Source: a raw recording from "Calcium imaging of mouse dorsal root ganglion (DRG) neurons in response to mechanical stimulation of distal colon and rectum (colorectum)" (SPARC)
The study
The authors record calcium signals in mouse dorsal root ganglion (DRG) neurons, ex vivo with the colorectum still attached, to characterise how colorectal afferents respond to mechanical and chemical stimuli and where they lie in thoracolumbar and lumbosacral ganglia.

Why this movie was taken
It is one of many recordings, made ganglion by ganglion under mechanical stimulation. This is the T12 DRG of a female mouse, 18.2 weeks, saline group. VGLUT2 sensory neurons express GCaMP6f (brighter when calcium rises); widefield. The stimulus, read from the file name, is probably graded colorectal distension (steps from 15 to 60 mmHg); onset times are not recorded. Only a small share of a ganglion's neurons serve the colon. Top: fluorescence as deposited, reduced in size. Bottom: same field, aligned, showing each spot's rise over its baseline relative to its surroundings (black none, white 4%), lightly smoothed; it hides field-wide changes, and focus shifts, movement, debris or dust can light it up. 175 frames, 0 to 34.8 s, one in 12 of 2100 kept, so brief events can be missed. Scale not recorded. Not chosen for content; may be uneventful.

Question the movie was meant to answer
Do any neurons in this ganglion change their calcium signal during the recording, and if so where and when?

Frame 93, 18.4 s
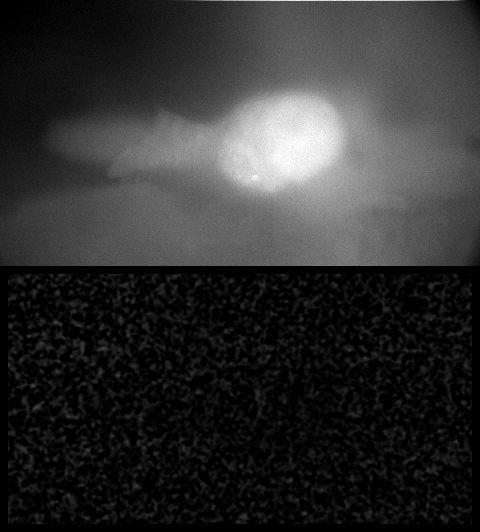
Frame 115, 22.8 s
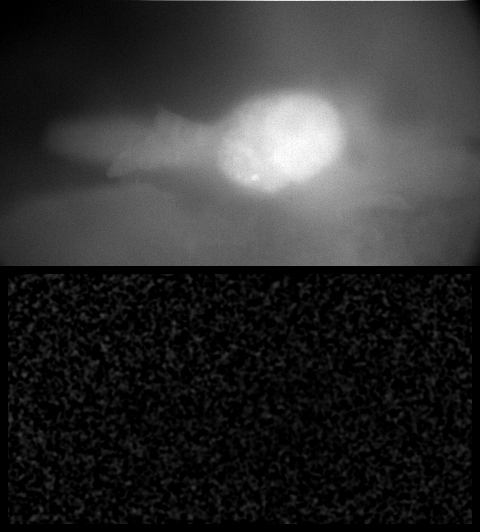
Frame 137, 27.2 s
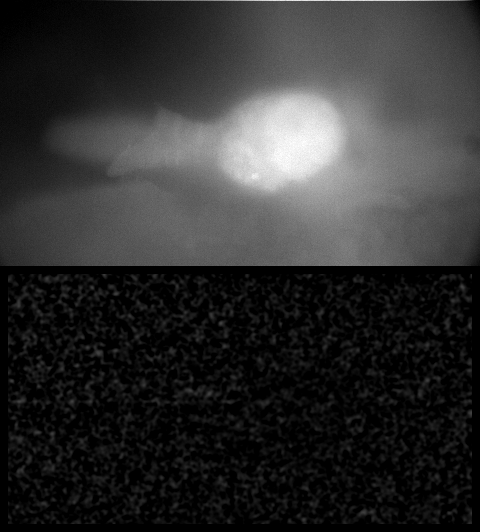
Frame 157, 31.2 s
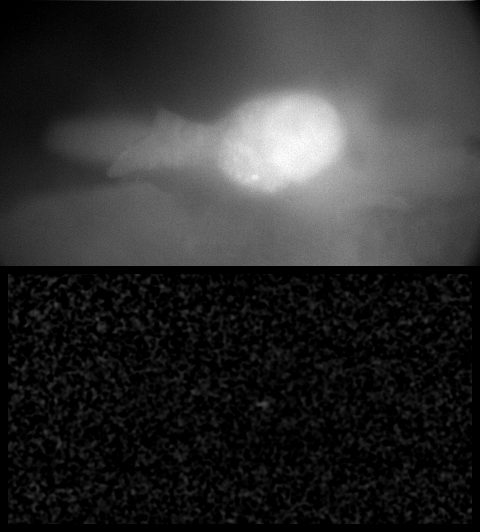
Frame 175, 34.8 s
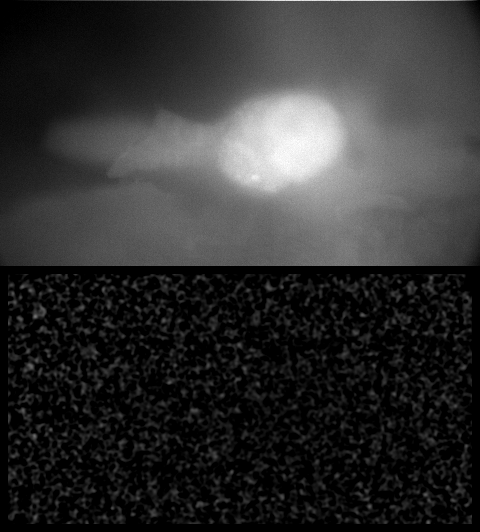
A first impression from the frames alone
One neuron probably fires three times, only after the two largest tissue pulls have begun. Seen: the same spot rises and fades in place. It peaks at 21.0 s, rises again from 24.4 s, and peaks again at 31.2 s, each time by roughly 0.7% over its surroundings. It is dark through the first two shifts of the tissue. Known: spikes that invade a DRG soma let calcium in, and GCaMP6f then decays more slowly than it rose. Inference: this is one active VGLUT2 neuron diluted by out-of-focus glow from its neighbours. If the shifts mark distension steps, its silence in the first two suits a high-threshold colonic afferent, which would be of interest because T12 is reported to hold few colonic neurons. Spontaneous firing fits the timing nearly as well. The middle rise is partly contaminated by movement across a fixed camera line.

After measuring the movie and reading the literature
Faint T12 spot brightens in two recordings
One faint spot in one mouse T12 sensory ganglion brightens and fades in two of four recordings, free of movement artefact, and is probably an active nerve cell, but part of its apparent rise comes from a fixed shadow and no link to bowel stimulation has been tested.

Missing first: no unstimulated baseline, stimulus log, tracer or full-rate trace is available, so neither a colonic origin nor a stimulus cause can be tested. The cell was not seen in the second focal layer (0 of 2 movies), which may simply be out of focus.

The first reader saw one spot in a T12 ganglion rise three times. The spot is there. Single bumps of its size also occur at 4 of 208 other positions at some time, so none alone is proof, and in longer windows it is ordinary. But no other position has three so large, and only one does after motion regression.

The spot has a trap beneath it. It sits on the upper rim of a round shadow that moves less than the tissue, close to a fixed camera line. Other rims rise as much during the largest shift, so much of the plateau in the last two steps is optical. Those rims do not show the three bumps. After rim correction, the first two steps stay near zero and the three later rises remain, at about 0.3-0.55%. The middle rise is the weakest: motion regression lowers it to z 1.3.

The best evidence is another movie. In the same layer during mucosal shear the same place brightens at 8-11.4 s and fades at constant tissue position (+0.65%, z 8.7). The only 4 of 208 positions exceeding it belong to one other active spot. The place was not chosen from that movie. The bumps are also in the unaligned image, so the display did not create them. One spot active in 2 of 4 recordings is probably one neuron.

The cause is open. Tissue steps near 5, 11.5, 18 and 24.4 s recur in two distension movies and fit the published 5-s steps of 15 to 60 mmHg, an inference. Quiet in the first two and active in the last two would suit a high-threshold afferent. But it rises again 1-4 s after the last step, and the shear episode is brief. Ongoing or contraction-driven firing fits about as well.

The nearest opened paper, PMC7991386, already reports thoracolumbar colorectal neurons and high-threshold classes; splanchnic recordings show high-threshold units and baseline discharge. What is left is one faint cell. Sensitivity to flow plus only high pressure would fall outside the four classes, but rests on one run of each stimulus.

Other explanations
1. Ongoing or contraction-driven firing (about 43%, within the neuron reading). For: rise at 30.4-32.8 s after the last step; shear episode ends while the tissue shift persists to about 26 s. Against: quiet for about 18 s in main. Test missing: no unstimulated baseline movie is available.
2. Shadow rim or fixed line explains all events (about 11%). For: location; plateaus match other rims; Lyr2_2 rise vanishes on rim correction. Against: other rims and 3 points near the line are flat in the bumps; shear event at constant shift.
3. Debris or local focus change (about 4%). For: a moving dark object in Lyr2_3. Against: same place within about 1 px in two movies, no travel seen.
4. Noise or chance (about 2%). For: single bumps matched by 4 of 208 positions. Against: three-bump sum and the independent shear movie.

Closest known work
Nearest: PMC7991386 (opened). Same method, protocol and T12-L2 ganglia; 456 colorectal neurons, 38.8% thoracolumbar; HT-muscular cells respond only at 30, 45 and 60 mmHg, muscular-mucosal cells to shear plus all four pressures. Left as new: at most one faint T12 spot active late in a distension run and once in a shear run; no new kind of response is shown.
PMC6513768 (opened by passages): same classes, 791 afferents, L5-S1 rather than T12.
PMC4983623 (opened by passages): mouse colonic splanchnic nerve recordings with high-threshold units (two first active near 40 mmHg) and baseline discharge; no ganglion level, no shear.
PMC11263295, PMC6288476, PMC12401814: search summaries only, not opened.

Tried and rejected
Rim artefact for everything: rejected for the bumps, accepted for much of the plateaus. Fixed line: points near it flat. Single-bump uniqueness: rejected, 4 of 208 match. Simultaneous recording of the two layers: camera pattern correlates 0.90 and brightness noise about 0, so treated as separate runs on one camera, though fine motion correlates 0.81. T13 movie for step timing: motion too irregular. Kinetics test not decisive at 5 frames/s.
Could processing have produced it? The bottom panel, which is aligned, smoothed and cut at zero, can light up a rim and did exaggerate the plateaus. The bumps are also in the unaligned top panel, so alignment and the display did not create them. Size reduction and keeping 1 frame in 12 limit kinetics and may miss brief events.

